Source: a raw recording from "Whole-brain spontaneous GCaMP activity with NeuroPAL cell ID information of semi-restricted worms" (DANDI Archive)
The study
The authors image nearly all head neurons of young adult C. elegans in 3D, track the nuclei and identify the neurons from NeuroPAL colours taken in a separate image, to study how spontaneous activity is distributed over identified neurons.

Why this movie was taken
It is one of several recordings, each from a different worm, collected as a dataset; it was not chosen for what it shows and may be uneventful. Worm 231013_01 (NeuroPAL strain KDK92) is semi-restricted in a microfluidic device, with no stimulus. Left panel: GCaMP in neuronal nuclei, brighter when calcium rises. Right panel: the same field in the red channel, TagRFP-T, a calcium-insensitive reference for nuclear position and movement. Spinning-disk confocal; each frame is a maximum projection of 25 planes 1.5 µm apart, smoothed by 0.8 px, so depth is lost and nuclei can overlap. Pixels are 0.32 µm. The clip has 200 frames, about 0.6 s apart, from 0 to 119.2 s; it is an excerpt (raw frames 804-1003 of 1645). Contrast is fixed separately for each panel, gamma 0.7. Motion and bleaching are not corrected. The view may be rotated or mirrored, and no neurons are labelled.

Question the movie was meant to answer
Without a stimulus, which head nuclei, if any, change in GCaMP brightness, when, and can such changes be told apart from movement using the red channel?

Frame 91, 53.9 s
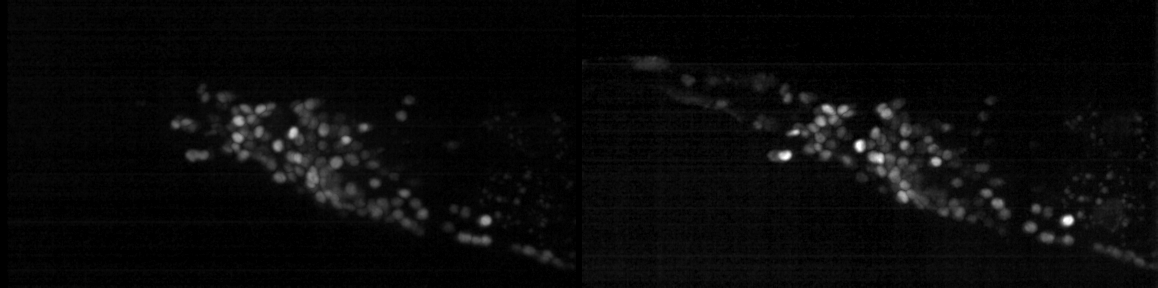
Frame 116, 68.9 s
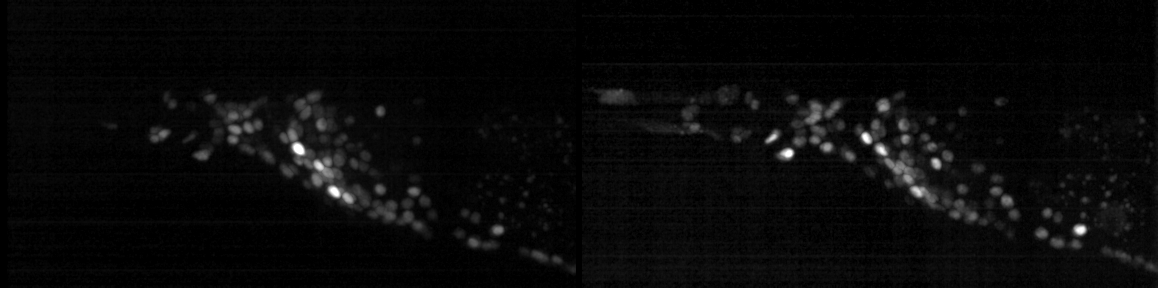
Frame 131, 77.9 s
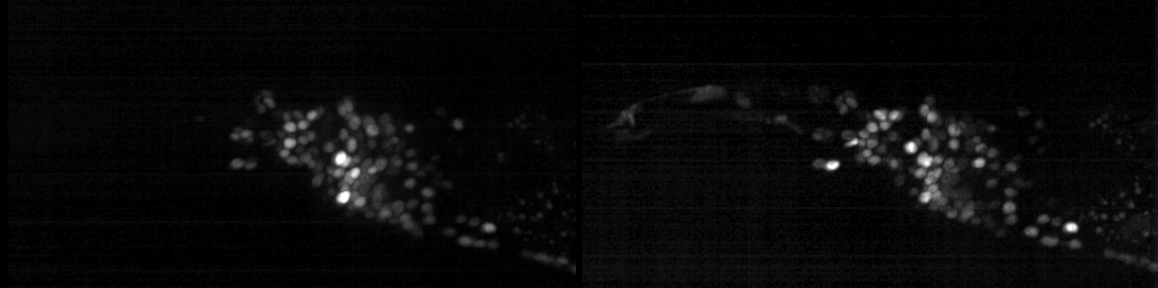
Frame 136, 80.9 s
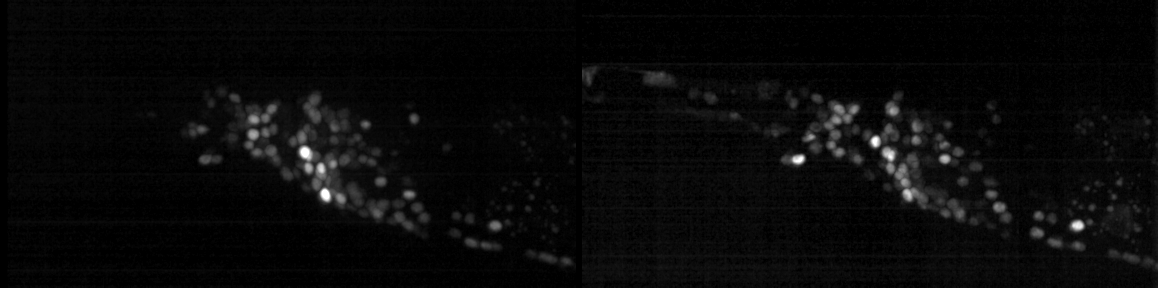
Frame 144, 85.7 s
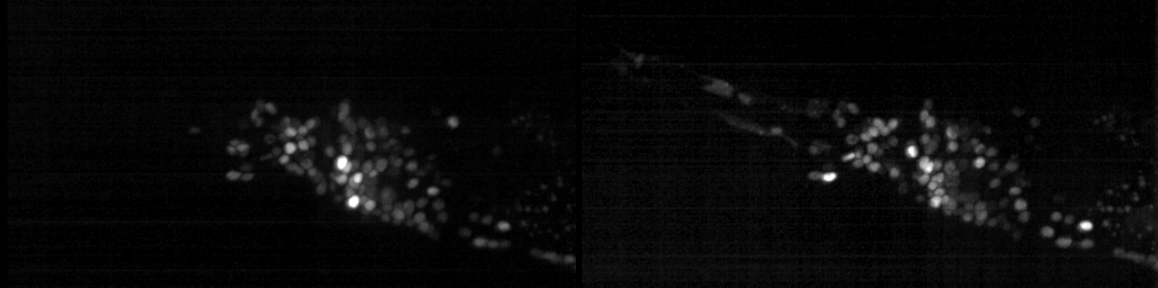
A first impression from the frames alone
An earlier set of ventral neurons appears to switch off before the late ventral group ignites, and does not return. Seen in the GCaMP close-ups: the round nucleus is among the brighter ventral cells at 0-6 s and 16-47 s, is weaker at 50.9-53.9 s, and is hard to pick out from about 57 s to the end. The front ventral nucleus is bright at 20-43 s and dim from about 57 s on. Both are neighbours of the later active cells but seem to be different cells. The notes report ventral fading near 50 s but not that it is lasting or specific to certain cells. Inference: the ventral ganglion may change from one active set to another, with the dorsal neurons active in between, rather than simply going from off to on.

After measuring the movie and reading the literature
Some worm neurons fade before others switch on
In one unstimulated worm, four ventral head neurons dimmed together starting about 10 seconds before a neighbouring group switched on, and the two the reader named stayed dim to the end of the clip, but five other worms do not show that order as a rule.

First, what could not be tested: neuron names, depth, crawling direction and the other 1445 raw frames. And one test came out against the wider claim: in the other worms only 11 of 32 falling cell regions lead the first riser, with a majority at one of six switches.

The observation itself holds. I warped every frame onto frame 78 using the red channel alone and read both colours at fixed places. The front ventral nucleus loses 63% of its GCaMP signal, and so does the round nucleus that best matches the description. Two ventral neighbours also fall, by 64% and 40%. Typical bright cells change by only 4-5%, so bleaching is not the cause. The dimming is visible in the unwarped frames too.

Red does fall with green in the front nucleus, which the reader would count as a refutation. Yet cells that brighten show red rising with green, by about a tenth of the green change. Removing that inferred leak makes its red flat (1.00). In the round nucleus and one neighbour the corrected red rises instead, a sign of overlap with other nuclei in the projection; that makes their size of fall less certain.

The timing is earlier than described. The four cells begin to fall at 39-43 s, or 41-43 s as a ratio to corrected red. The first strong rise starts at 53-54 s, after a weak ramp from about 47-50 s. Nine other opposed regions fall later, at 49-59 s, and some brighten first. So for this worm the reader's sequence is right: an early set, other cells in between, then the late set. Neither named nucleus recovers by 119 s, though one of the added cells partly returns near 103 s; the excerpt cannot show whether the loss lasts.

The fall is not a sufficient trigger. The same cells dipped near 9-13 s and recovered without ignition, and the lasting fall also starts as the head is pulled back. Averaged over all opposed cells the lag is zero.

The simplest explanation is the known alternation between forward-active and reversal-active command populations, reported in moving and immobilised worms and as long AVA and RME states. Three early-falling cells dim, and a late cell brightens, when the head is pulled back. But cell 20, another fading cell, behaves the opposite way, so the labels are inference. Opposed sets are clear in four of five other worms. Commands are already known to be predictable up to 30 s ahead. The dataset record lists no publication.

What is left is narrow: at one switch in one worm, four of 15 opposed regions let go first. The full named recording could decide whether that is a stage or a coincidence.

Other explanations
1. Bleaching: against, median change 4-5%, many cells rise, falls start together at 41-43 s. About 0.02.
2. Motion, depth or overlap: a maximum projection hides depth, so a nucleus could be mixed with one above or below. Cell 22 is isolated in the unwarped frames with flat corrected red: about 0.04. Cells 49 and 44 are contaminated, but a neighbour added on top would raise rather than lower the signal: about 0.1.
3. Wrong cell followed: registration used red only; the local-peak control gives the same timing for 22 and 49 but fails for 44. About 0.05.
4. Separate event: a contraction-linked or oscillatory dip that happened to precede ignition. For: the same cells dipped near 9-13 s without ignition and recovered, and this fall starts as the head is pulled back near 40 s. Against: this time they did not recover. Not excluded; about 0.4.
5. Slow indicator decay would delay falls, so it cannot create the lead (established knowledge).

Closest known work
Nearest: PMC7014571 (Kaplan 2020; passages opened). Forward-active neurons correlate with each other and anticorrelate with reverse-active ones, also in immobilised worms, citing Kato 2015. Same: two opposed sets. Differs: neurons identified; the passages read do not address some forward cells fading about 10 s early. What is left as new is only that timing, seen at one switch.
PMC13661047 (passages opened): anticorrelated, bistable, prolonged AVA and RME states. Differs: bacterial or buffer stimulus; no such timing in the passages read.
PMC6624016 (passages opened): population activity predicts motor commands up to 30 s ahead, so early change before a switch is expected. Differs: a phase model, not particular cells.
PMC8570696 (passages opened): AIY, RIB, AVB active in forward runs; AVA, AIB, RIM in reversals; RIM tyramine inhibits AVB.
PMC5436637 (one passage opened): many neurons correlate with reversals in a moving worm.

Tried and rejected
- First backward registration failed before frame 50 (0.65-0.87); redone to >=0.93.
- Bleaching, red-parallel loss and occlusion tested; rejected for cell 22, less securely for 49 and 44.
- 'Fall consistently precedes rise' tested in the other movies; not supported.
- All 15 opposed ROIs refitted, with and without red correction: 6 early, of which 4 are clean.
- Cell 46 (315,156) considered as the 'large round nucleus': peaks near 14 s, tracking drop-outs, rises again at 50 s; cell 49 fits better.
- Neurons could not be named.

